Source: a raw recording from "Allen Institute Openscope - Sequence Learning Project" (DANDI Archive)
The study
Head-fixed mice on a running wheel passively watch three 2 s natural movie clips (A, B, C) while several visual cortical areas are imaged. It asks whether neurons come to predict a learned sequence, and whether this is common to several areas.

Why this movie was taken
One of many training recordings, not chosen for its content. Mouse 703100 (male, 135 days, Cux2-CreERT2;Camk2a-tTA;Ai93) is awake, 57 min into the session: random order after 500 A-B-C repeats, with no earlier training on record. Two-photon imaging of posteromedial visual cortex (PM), 278 µm deep. GCaMP6f in upper-layer excitatory neurons brightens when a cell fires. Left: fluorescence, fixed contrast. Right: same field as dF/F against each pixel's median in the clip, 0% black to +65% white, extra smoothing, dim pixels damped; steadily bright cells can look dark there. Flickering speckle is noise. Four raw frames averaged per frame, about 0.37 s apart, 0-59.58 s; pixel 1.2 µm. Authors motion-corrected; no bleaching correction. Grey screen until 0.9 s, then every 2 s: C A A C C C A grey B C grey grey A A C B C B grey A C A grey B C B B C A B. Running: 15-32 cm/s (3 s means).

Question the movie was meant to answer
Which cells change brightness, when, and is there any relation to the clips, grey screen or running?

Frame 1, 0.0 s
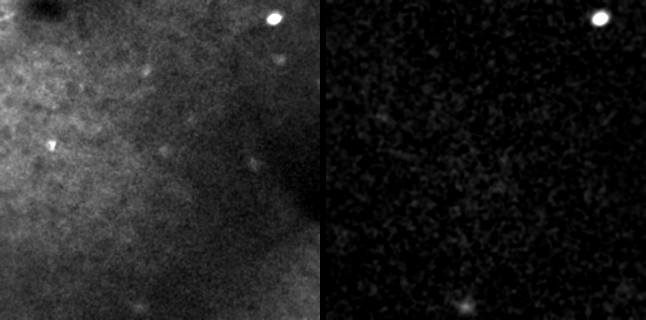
Upper-layer excitatory neurons in PM, a higher visual area, are sitting in mostly quiet cortex here, with one cell strongly active. These neurons combine input from primary visual cortex, neighbouring areas and thalamus, and in mouse visual cortex generally, running and arousal also change their firing. Spikes open voltage-gated calcium channels; calcium binds GCaMP6f, which brightens quickly and fades over several hundred milliseconds, so brightness is a smoothed, delayed report of spiking. The diffuse glow between somata is neuropil, the mixed signal of axons and dendrites; the dark patches are probably blood vessels or their shadows.

The mouse has just had 500 A-B-C repeats, and the clips now come in random order. The test is whether cells follow a clip, its place in the learned order, the grey screen or running.

The screen is grey at this moment, yet one soma on the dim-neuropil side far exceeds its own median, so it has probably just fired a burst that no current clip explains. A second, much fainter cell at the far edge of the field is modestly raised. Another compact soma, amid the brighter neuropil, is bright in fluorescence but not in dF/F, so it is near its usual level. Its brightness could reflect high resting calcium or strong expression. One frame cannot separate spontaneous, running-related or lingering visual activity.

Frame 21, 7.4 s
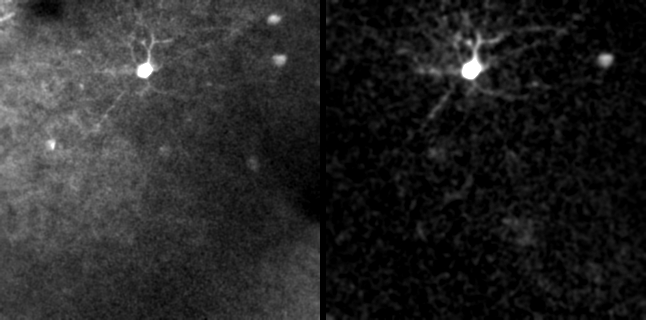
Neurons in this patch of PM fire strongly but sparsely and at different times. Late in the opening grey, fine beaded processes light in the brighter neuropil (0.4-0.7 s) and fade as C begins; they are probably axons with boutons, or spiny dendrites. The cell active during grey stays raised through the first C and fades during A. That is slow for GCaMP6f, so it probably kept firing or cleared calcium slowly, rather than firing the single burst I suggested. A close neighbour is bright by 0.6 s into C and then fades.

In the first A, a neuron nearer mid-field, which I will call the early-bursting neuron, rises and subsides; near the clip's end, the cell just below the grey-active one flares with its dendrites. That cell declines through the second A, then climbs again as the second C starts. By 7.4 s, about 0.5 s into that C, the early-bursting neuron has fired again, much harder, lighting its dendrites too. In both, back-propagating spikes probably opened dendritic calcium channels; dendritic inputs could contribute.

Neither cell rose comparably in the first C, so clip C alone does not explain these events. The staggered responses argue against one shared running signal, but there are too few repeats to assign tuning.

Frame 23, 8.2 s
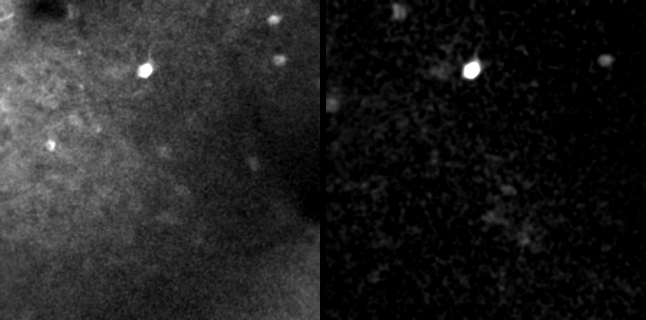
The early-bursting neuron's strong calcium signal is now retreating from its dendrites toward the soma, 1.3 s into the second C. The fine branches dim by 7.8 s and are almost gone by 8.2 s, leaving only a stub of the thick upper dendrite, so the intense firing has probably eased. Thin dendrites generally clear calcium faster than somata because pumps in their membrane serve a small volume. The soma is still at the display ceiling, so its own decline, or some continued firing, could be hidden.

A diffuse patch beside that soma peaks at 7.8 s, while the branches are already fading. This different timing suggests other neurites or an out-of-focus cell rather than the neuron's own dendrite.

The cell below the grey-active one keeps fading. Two other spots, one beside the dark vessel-like patch and one at the edge of the brighter neuropil, rise faintly over both frames. They are probably weakly active cells responding later in C, but one occurrence cannot establish tuning.

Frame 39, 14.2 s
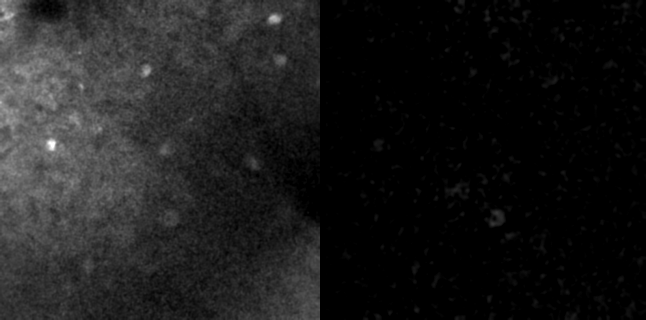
Three C clips in a row now separate possible C-locked activity from one-off bursts. In the brightest neuropil, a spot at the field edge is raised 1.0-1.3 s into each clip (8.2, 10.1 and 11.9 s) but not near the clip starts. Beside the grey-active cell, a soma rises 0.3-0.6 s into the last two Cs. It lies about 14 µm from the neighbour that rose during the first C, so it is probably a different cell. Both probably follow different moments of C, despite the broken A-B-C order.

The early-bursting neuron shows no comparable new burst. Its soma stays very bright at 9.3 s, falls, rebounds slightly at 11.2-11.5 s, early in the third C, and is almost at its usual level by 12.3 s. That is probably calcium clearance with a few added spikes. Repeating C is therefore not enough to drive a strong burst, though adaptation could contribute.

A cell about 150 µm below it flares mainly in the middle C, from 9.7 to 10.4 s, and decays; it also rose faintly at a similar phase of the first two Cs. Most cells are quiet as A begins; at 14.2 s another soma brightens weakly as a ring, consistent with GCaMP6f being kept out of its nucleus.

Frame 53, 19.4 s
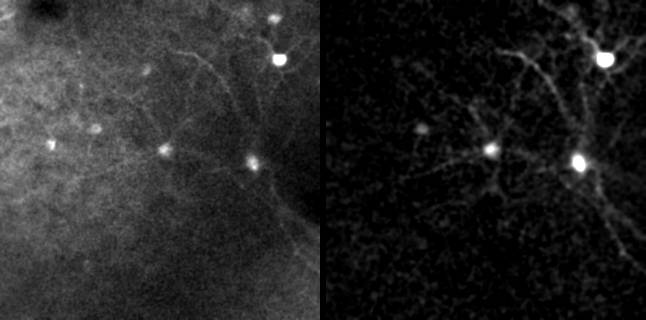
Several PM neurons now fire in quick succession after about 4 s without a strong burst. Across the grey screen and the B clip, activity is brief or weak: a compact spot near the field edge at 15.6 s, and a small soma low on the dim-neuropil side late in B, at 18.2 s.

At 19.0 s, as C begins, the cell just below the grey-active one lights with its dendrites, together with a cell in brighter neuropil. By 19.4 s, 0.5 s into C, a neuron at mid-field, the central neuron, and a second cell on the dim-neuropil side blaze with their dendrites, while the brighter-neuropil cell already fades. Calcium reaching this far probably reflects bursts whose spikes back-propagate.

The central neuron is not the early-bursting neuron: it lies about 100 µm away, and that cell stays quiet now. Of the four cells here, only the one below the grey-active cell was also rising early in C at 7.4 s, then after A and now after B, so the learned B-to-C order is not required for it. For the others, one burst cannot show what C or its order contributes.

Shared input at C's start is likely, but this near-synchrony weakens my earlier case against a shared running or arousal signal.

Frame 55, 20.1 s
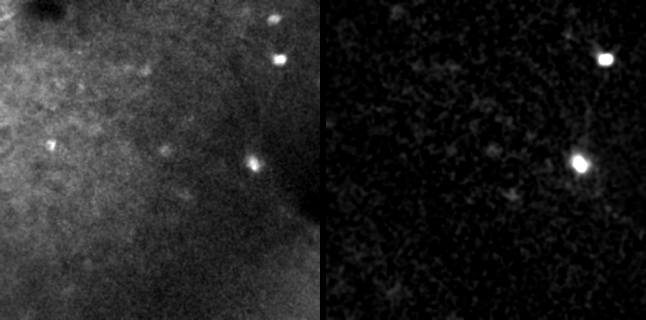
The shared burst is ending cell by cell, 1.2 s into C. The central neuron dims steeply by 19.7 s and is nearly at its usual level by 20.1 s, so it probably fired only a brief burst. The weaker cell in brighter neuropil is already down by 19.7 s. The two dim-neuropil cells keep very bright somata while their dendrites fade, again fitting faster calcium clearance in thin branches. Their somata are at the dF/F ceiling, so slow clearance and continued firing cannot be separated. A shared input may have started these responses, but each cell's firing and calcium handling probably shape how long they last.

A faint spot below the central neuron rises 0.8-1.2 s into C. It sits about 10 µm from the cell that flared in the middle C, so it is probably a close neighbour with a similar preference. The C-locked spot at the field edge shows no clear rise, which weakens my case that it follows C.

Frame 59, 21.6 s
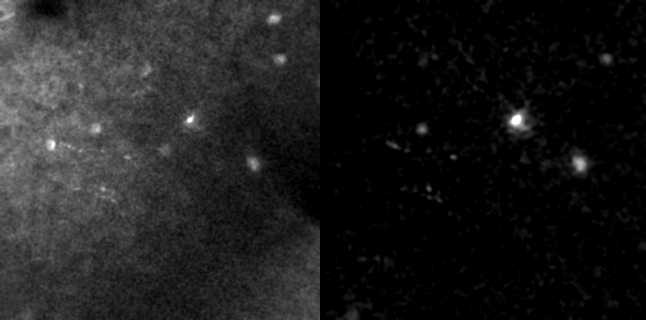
PM activity now returns to one member of the burst group and passes to a new cell as clip C gives way to grey at 20.9 s. The brighter-neuropil soma that fired at 19.0 s lights again with its dendrite at 20.9 s, peaks at 21.2 s after the branch has faded, and is dim by 21.6 s, suggesting a second short burst. Averaging blurs whether this burst belongs to late C or its offset.

A second cell, between the central neuron and the dim-neuropil pair, rises faintly at 21.2 s and blazes at 21.6 s, well into grey. Offset, missing A, or spontaneous or running-related firing could explain it; the earlier grey, after A, drove no strong flare, so grey alone is not enough. Thin beaded processes also brighten in the brighter neuropil, probably axons with boutons or spiny dendrites. They occupy the same places as the beads at 0.4-0.7 s, also in grey; the steadily bright soma near one shows no matching rise.

The dim-neuropil pair now decays, the upper cell faster, with no sign of renewed bursts: mostly calcium clearance.

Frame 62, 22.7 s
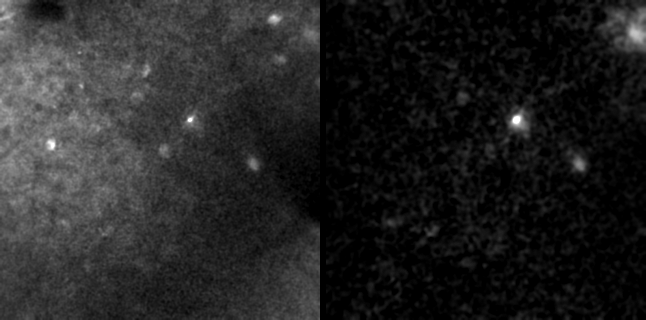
One PM neuron fires again with no change on the screen. The cell that blazed 0.7 s into grey, between the central neuron and the dim-neuropil pair, falls steeply by 22.0 s and is only weakly raised at 22.3 s. At 22.7 s, still in the same grey period, it is intensely bright again. Calcium clearance cannot produce that rebound, so it probably fired a second burst. The offset of C alone cannot easily explain both; recurrent, running-related or spontaneous drive remains possible. Slight focus movement could exaggerate the dip at 22.3 s.

A broad glow also grows at the far corner from 22.3 s, probably a cell partly out of focus or active neuropil. By 22.7 s a faint lift spans the field, as at 17.5 s, fitting diffuse neuropil activity or movement.

Other cells fall silent: the short-burst cell and upper pair member reach near-usual levels, the beaded processes fade, and the lower member keeps decaying slowly. Renewed firing is therefore not general.

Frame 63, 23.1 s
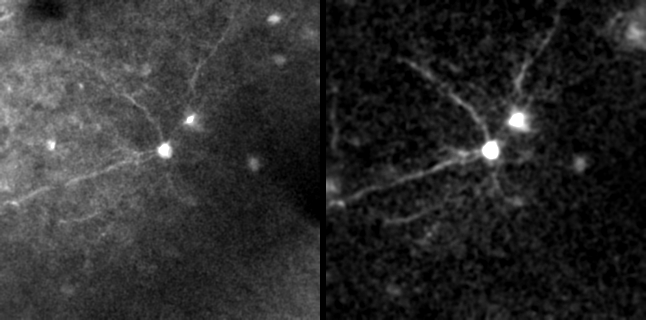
The central PM neuron now bursts with no clip on the screen, about 2 s into grey. Near its usual level at 22.3 s and only faintly raised at 22.7 s, its soma and several dendrites blaze by 23.1 s, so many spikes probably arrived within a few hundred milliseconds and back-propagated into its branches. A separate thin segment below them is probably another of its dendrites crossing the focal plane, though it could belong to another cell.

This weakens my view that shared input at C's start drives this neuron: its one earlier burst came in C, but C is not required. The grey simply continues here, though a new 2 s slot began at 22.9 s, so expecting a clip cannot be excluded; recurrent, running-related or spontaneous drive also fits.

Its neighbour, already bursting, also lights a process aligned with its soma, probably its dendrite, which suggests further firing. A spot at the field edge in brighter neuropil also rises. The neuropil as a whole brightens by about 12%, with no sideways shift of the field, so diffuse activity is likely. The corner glow eases slightly and the lower dim-neuropil cell is unchanged, so only some cells join this field-wide rise.

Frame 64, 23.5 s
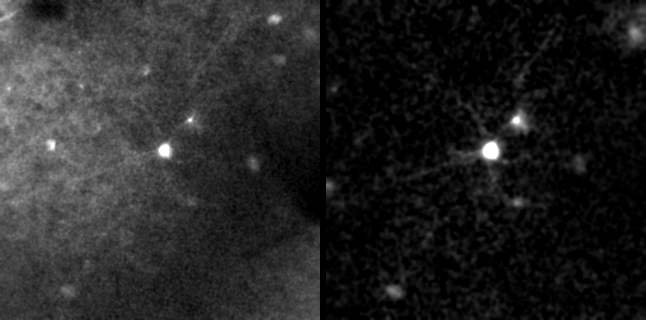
The central PM neuron's burst has largely ended within about 0.4 s, still in grey. Its long dendrites have lost most of their calcium signal and only short stubs glow beside the soma, the same fast branch clearance as after its burst at 19.4 s. The soma stays at the display ceiling, so it could be clearing slowly or still firing a little. The separate thin segment disappears together with these branches, which modestly supports its being this neuron's dendrite.

The neighbour that burst twice in grey also falls sharply: its process is nearly gone and its soma shrinks to a bright core with a dimmer surround, so its firing has probably eased too.

Meanwhile, a soma far from both, near the field's lower edge, becomes clearly raised. A spot just below the central neuron stays visible. Activity is thus staggered even without a clip, which fits local or spontaneous drive, although running-related input could recruit cells at different delays.

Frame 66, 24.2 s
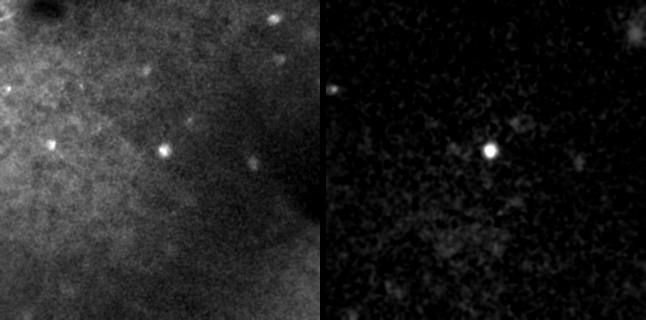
The late-grey burst is now mostly calcium clearance. The central neuron's remaining dendritic signal is gone by 23.8 s, while its soma, still at the dF/F ceiling, shrinks and dims in fluorescence by 24.2 s, so renewed strong firing is unlikely. A diffuse patch beside it remains after the branches fade, as happened beside the early-bursting neuron at 7.8 s, again suggesting separate neurites or an out-of-focus cell.

The twice-bursting neighbour falls faster, to a crescent and then a faint ring around its probably GCaMP-poor nucleus. The bright core I placed in its soma lay at this ring's edge, so it was more likely a dendrite's base. The lower-edge soma and the spot below the central neuron also fade, suggesting brief firing.

Activity has not stopped: a compact spot at the edge of the brightest neuropil rises by 23.8 s and strengthens by 24.2 s. It lies nearly 20 µm from the spot I linked to late C, so it is probably a different cell and says nothing about that link. A patch of neuropil below the central neuron also brightens, probably from local input.

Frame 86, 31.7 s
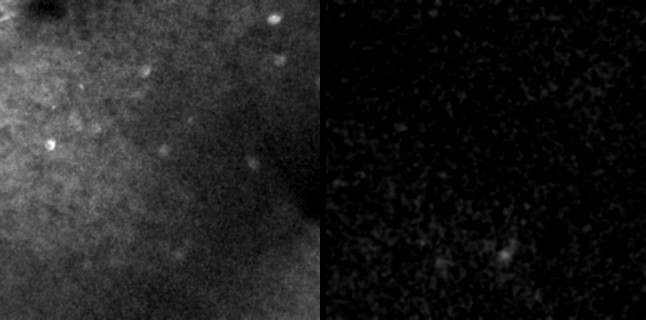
PM's firing falls from the late-grey bursts to sparse, mostly weak responses as the clips resume. At 24.6 s, still in grey, a branched dendrite-like process and a soma well below the central neuron light up, and another soma flares at the lower field edge at 24.9 s; all fade early in A. The central neuron's soma dims through A and is near its usual level by about 27.2 s, consistent with calcium clearance without another strong burst. A soma about 30 µm above the lower dim-neuropil cell, silent in the earlier bursts, is bright 0.4-0.8 s into A (25.3-25.7 s), then fades. It probably fired briefly, perhaps driven by clip onset, but the next A drives no new rise.

At 28.7 s, late in A, a soma close beside the central neuron lights weakly, before C begins, so C cannot be the cause. The supposed late-C spot does not rise in this C. The soma beside the grey-active cell that followed early C does rise weakly, 0.5 s in, which keeps that link open.

Now, 0.8 s into B, another soma well below the central neuron brightens with a faint upward process, probably its dendrite. It was already faintly raised late in C, at 29.8 s, so weak B-evoked or spontaneous firing both fit.

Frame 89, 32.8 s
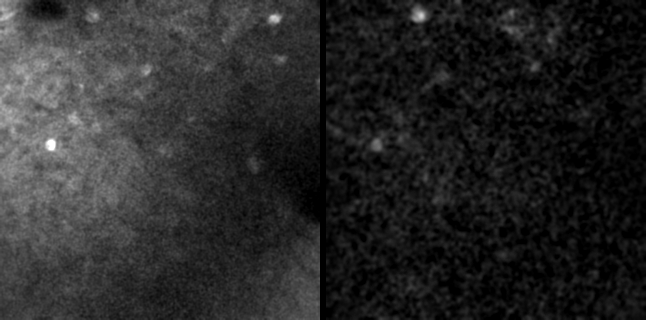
PM activity passes between a few weakly firing cells as B ends, with no strong burst or lit dendritic tree. The soma below the central neuron dims by 32.0 s and is near its usual level by 32.4 s, so its response early in B was brief. At 32.4 s another soma in the brighter neuropil rises weakly as a ring, and by 32.8 s only a vague smear remains.

At 32.8 s, 1.9 s into B, a compact soma near the dark vessel-like patch brightens abruptly. It lies about 20 µm from the spot seen there late in C at 8.2 s, so it is probably a different cell. The steadily bright soma also exceeds its median by about 20%, more than its surroundings, probably from extra firing on high resting fluorescence. Clip C is only about to start, so late-B or spontaneous drive is likelier.

Neuropil across the field brightens by about 11% at the same time. The field does not shift sideways, so diffuse neuropil activity is likelier than movement, although a slight focus change cannot be excluded and keeps the smaller rises uncertain.

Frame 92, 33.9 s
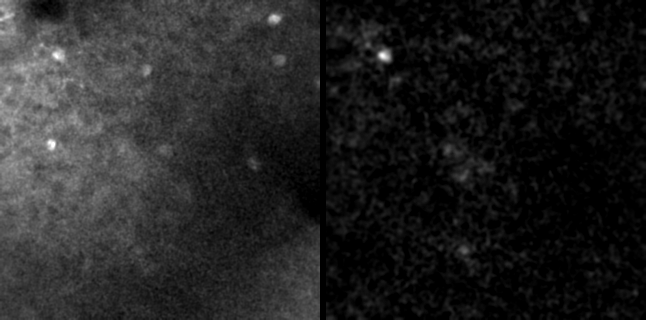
PM answers this B-to-C change with weak, staggered firing rather than the near-joint burst at 19.4 s. By 0.2 s into C a cell between the steadily bright soma and the central neuron has begun to rise; it peaks at 0.6 s and is fading at 1.0 s, probably a few C-evoked or spontaneous spikes. The central neuron stays near its usual level with no lit dendrites, so B followed by C is not enough to drive it; internal state or running may gate that burst.

The cell below it that flared in the middle C at 10.1 s rises again, most at 0.6 s. So does the soma beside the grey-active cell, at the same early phase of C as before; both keep a C preference plausible. At 1.0 s a soma in the brightest neuropil turns on sharply, so it has probably just fired several spikes. Whether a faint fragment beside it is its dendrite is unclear.

The spot near the vessel-like patch has faded. The steadily bright soma returns to its usual level over about 0.7 s while the neuropil lift subsides more slowly. That gradual decay fits real calcium signals better than a focus change.

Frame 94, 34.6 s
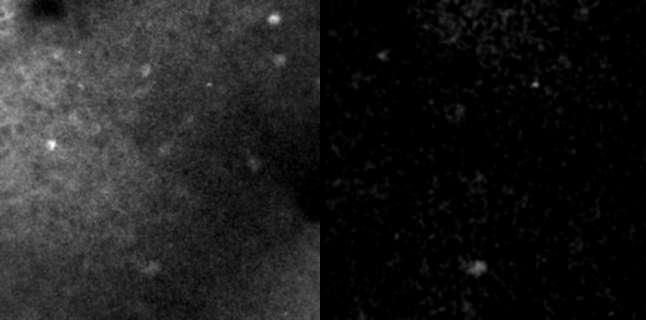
PM's late-C firing stays sparse, passing from one cell to others rather than recruiting a joint burst. The soma that switched on in the brightest neuropil stays bright 1.4 s into C, then collapses to a faint crescent by 1.7 s. It probably fired briefly and cleared its calcium, although the abrupt, lopsided fall could include slight focus movement.

As it fades, a soma far below the central neuron brightens clearly at 34.6 s. It lies beside the weakly raised cell seen there at 33.9 and 34.3 s rather than on it, so a neighbour has probably started firing. Another soma emerges as a weak ring, probably from a few spikes. A tiny speck also lights, in the same place as at 8.6-10.1 s and 29.8 s. All those times fall in C, so it is probably a neurite crossing the plane that tends to be active in C, rather than noise.

The central neuron stays quiet. The supposed late-C spot at the field edge shows no clear rise even 1.4 s into C, its earlier active phase, so reliable C-locking of that spot now looks unlikely.

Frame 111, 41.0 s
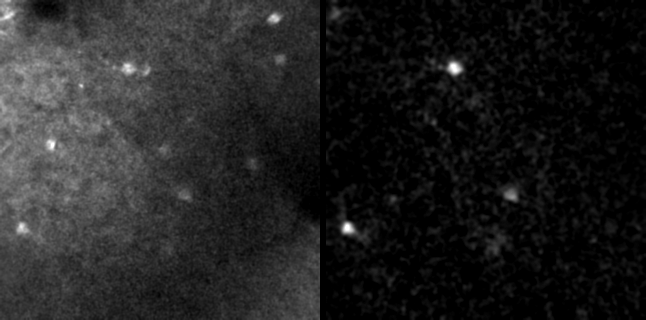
PM stays sparse through B, then activity appears in thin processes during grey before somata fire again. The far-lower soma has faded 0.8 s into B, while another beside the vessel-like patch brightens. From 36.1 to 36.9 s the small soma low on the dim-neuropil side rises, as it did late in the earlier B at 18.2 s, so it may follow the end of B.

At 38.0 s, about 1.1 s into grey, beaded processes light up in the brighter neuropil. By 38.7 s they form longer strands, and in A they fade by about 39.8 s. They are the same processes seen at 0.4-0.7 s and 21.6 s, each time in grey and not in between, although the grey at 14.9 s did not drive them. The steadily bright soma shows no matching rise, so passing axons with boutons, or dendrites of an out-of-plane cell, are likelier than its own branches. A grey link now looks plausible.

At 40.6 s, late in A, a soma in the upper brighter neuropil and one at the field corner are already bright, so C did not start them. By 41.0 s the upper soma is still brighter, the corner cell has faded, and a soma low in the brighter neuropil and a moderate one near mid-field have joined. C began only 0.1 s earlier, so late-A, spontaneous or very early C firing could explain these two.

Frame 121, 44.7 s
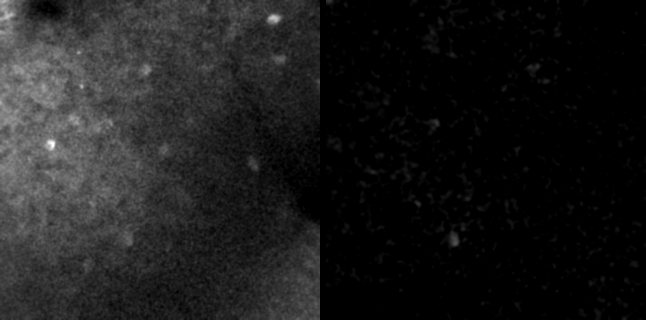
C's first half brings a brief burst from a few PM neurons, then firing dies down through the following A. The two somata that were brightest at 41.0 s part ways. By 0.8 s into C, the one in the lower part of the brighter neuropil has dropped to a faint trace. The upper one, active since late A, has brightened further, with a faint beaded process running from it that is probably its dendrite. Its firing therefore probably continued into C.

Another soma has switched on strongly by then: the neighbour of the grey-active cell that also rose early in the first C. Looping processes light beside the dark vessel-like patch too. The processes fade by 42.1 s; the upper soma is nearly down by 42.8 s and the neighbour by about 43.2 s, consistent with clearance after short bursts. The tiny speck is lit again from late C into early A.

During A, only weak rises remain, including a soma low in the field at 44.7 s. Diffuse signal also falls from 41.7 to 44.7 s, fitting quieter neuropil, though slight focus drift could contribute. C-evoked firing is likeliest for the recurring neighbour; spontaneous firing remains possible for the rest.

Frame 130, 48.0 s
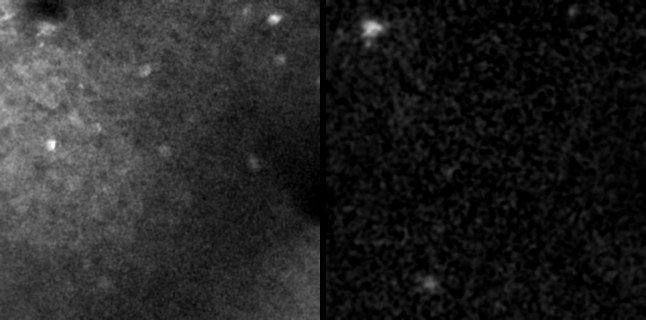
PM keeps firing without a clip, passing activity from somata to thin processes during grey, then to a different cell as B plays. The soma low in the field that rose late in A peaks at 45.1 s. By then, 0.2 s after A ended, the upper soma that was bright at 41.0 s has flared again, and at 45.4 s a third soma joins. The upper one is nearly down by 45.8 s and the third by 46.2 s, so both probably fired briefly. Late A, its offset or spontaneous drive could explain them.

Beads then appear in the brighter neuropil from 46.2 s and form short strands by 46.5 s. They are the same processes as at 0.4-0.7, 21.6 and 38 s: four of five grey periods so far, and never starting in a clip, which clearly strengthens a grey link. A soma low in that neuropil also rises, too early to be responding to B.

By 47.7 s, 0.8 s into B, the strands are gone and the cell beside the dark vessel-like patch is bright, with faint branches radiating from it. It also brightened 0.5-0.8 s into B at 35.4-35.7 s, but not in the two earlier Bs. Its soma strengthens by 48.0 s as the branches fade, fitting a real burst. The accompanying neuropil lift, about 5%, is probably diffuse activity, since the field does not shift sideways.

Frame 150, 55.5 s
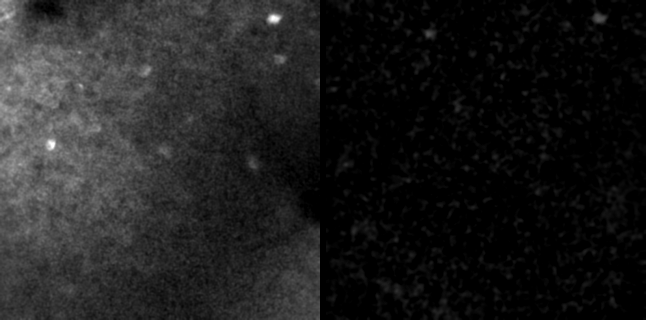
PM fires in scattered cells through C, then one neuron bursts strongly in each of two B clips. The cell beside the vessel-like patch has largely cleared its calcium by 49.2 s, rises weakly 1 s into C, and stays quiet in both following Bs, so B alone does not reliably drive it. In this C the recurring neighbour of the grey-active cell also rises 0.6 s in.

At 51.4 s, 0.5 s into B, the grey-active cell itself bursts and lights its dendrites; by 51.8 s only its soma remains at the dF/F ceiling. It fades, rises again at 53.2 s, early in the next B, and is still weakly raised at 55.5 s, so it fired at least twice. The central neuron is moderately bright at 51.0 s, as B begins, and subsides by 51.8 s. The glow at the far corner also returns from 53.2 s.

The small soma low on the dim-neuropil side brightens late in B at 48.4 s and again at 52.1-52.5 s, as at 18.2 and 36.5 s, though not in every B. This is now the better case for a clip-linked cell.

The central neuron shows no burst in the two Cs that follow B, further evidence that B-to-C is not sufficient. The faint lift at 54.4 s, strongest in the brighter neuropil, could be weak diffuse activity.

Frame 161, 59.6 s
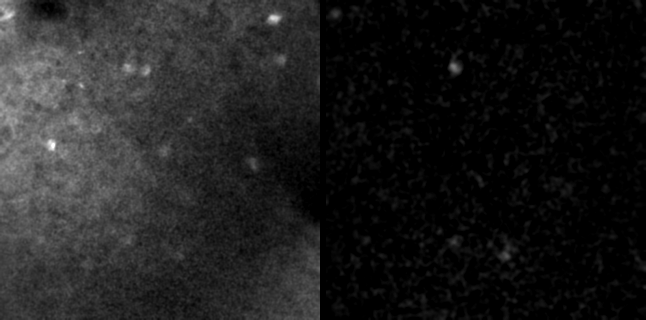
PM falls almost silent through late C and most of A, then a few scattered neurons fire just before B. The grey-active cell returns to near its usual level by 57.3 s. At 58.5 s, 1.6 s into A, the cell at the field corner near the dark vessel-like patch flares hard and the upper soma seen at 41.0 and 45.1 s brightens moderately. At 58.8 s a soma low in the field joins, with a faint upward process, probably its dendrite; it is the one that rose at 44.7-45.8 s, at the end of the previous A. The accompanying neuropil glow could be shared input.

The corner cell also rose 1.6-1.7 s into three earlier As (4.5, 14.5 and 40.6 s), which were followed by A, grey and C. Late A itself therefore explains it better than expectation of B, although half the As drove no rise.

At 59.6 s, 0.7 s into B, the corner and lower cells have largely cleared their calcium, while the upper one stays raised. Another soma low in the field rises weakly: the cell seen early in B at 31.7 s. It has now been raised, weakly, at about this phase in six of seven Bs.

This is the clip's only A-to-B change, so sequence effects cannot be tested. Overall, no cell answers every repeat, but a few weak or intermittent cells favour particular moments of A, B or C.

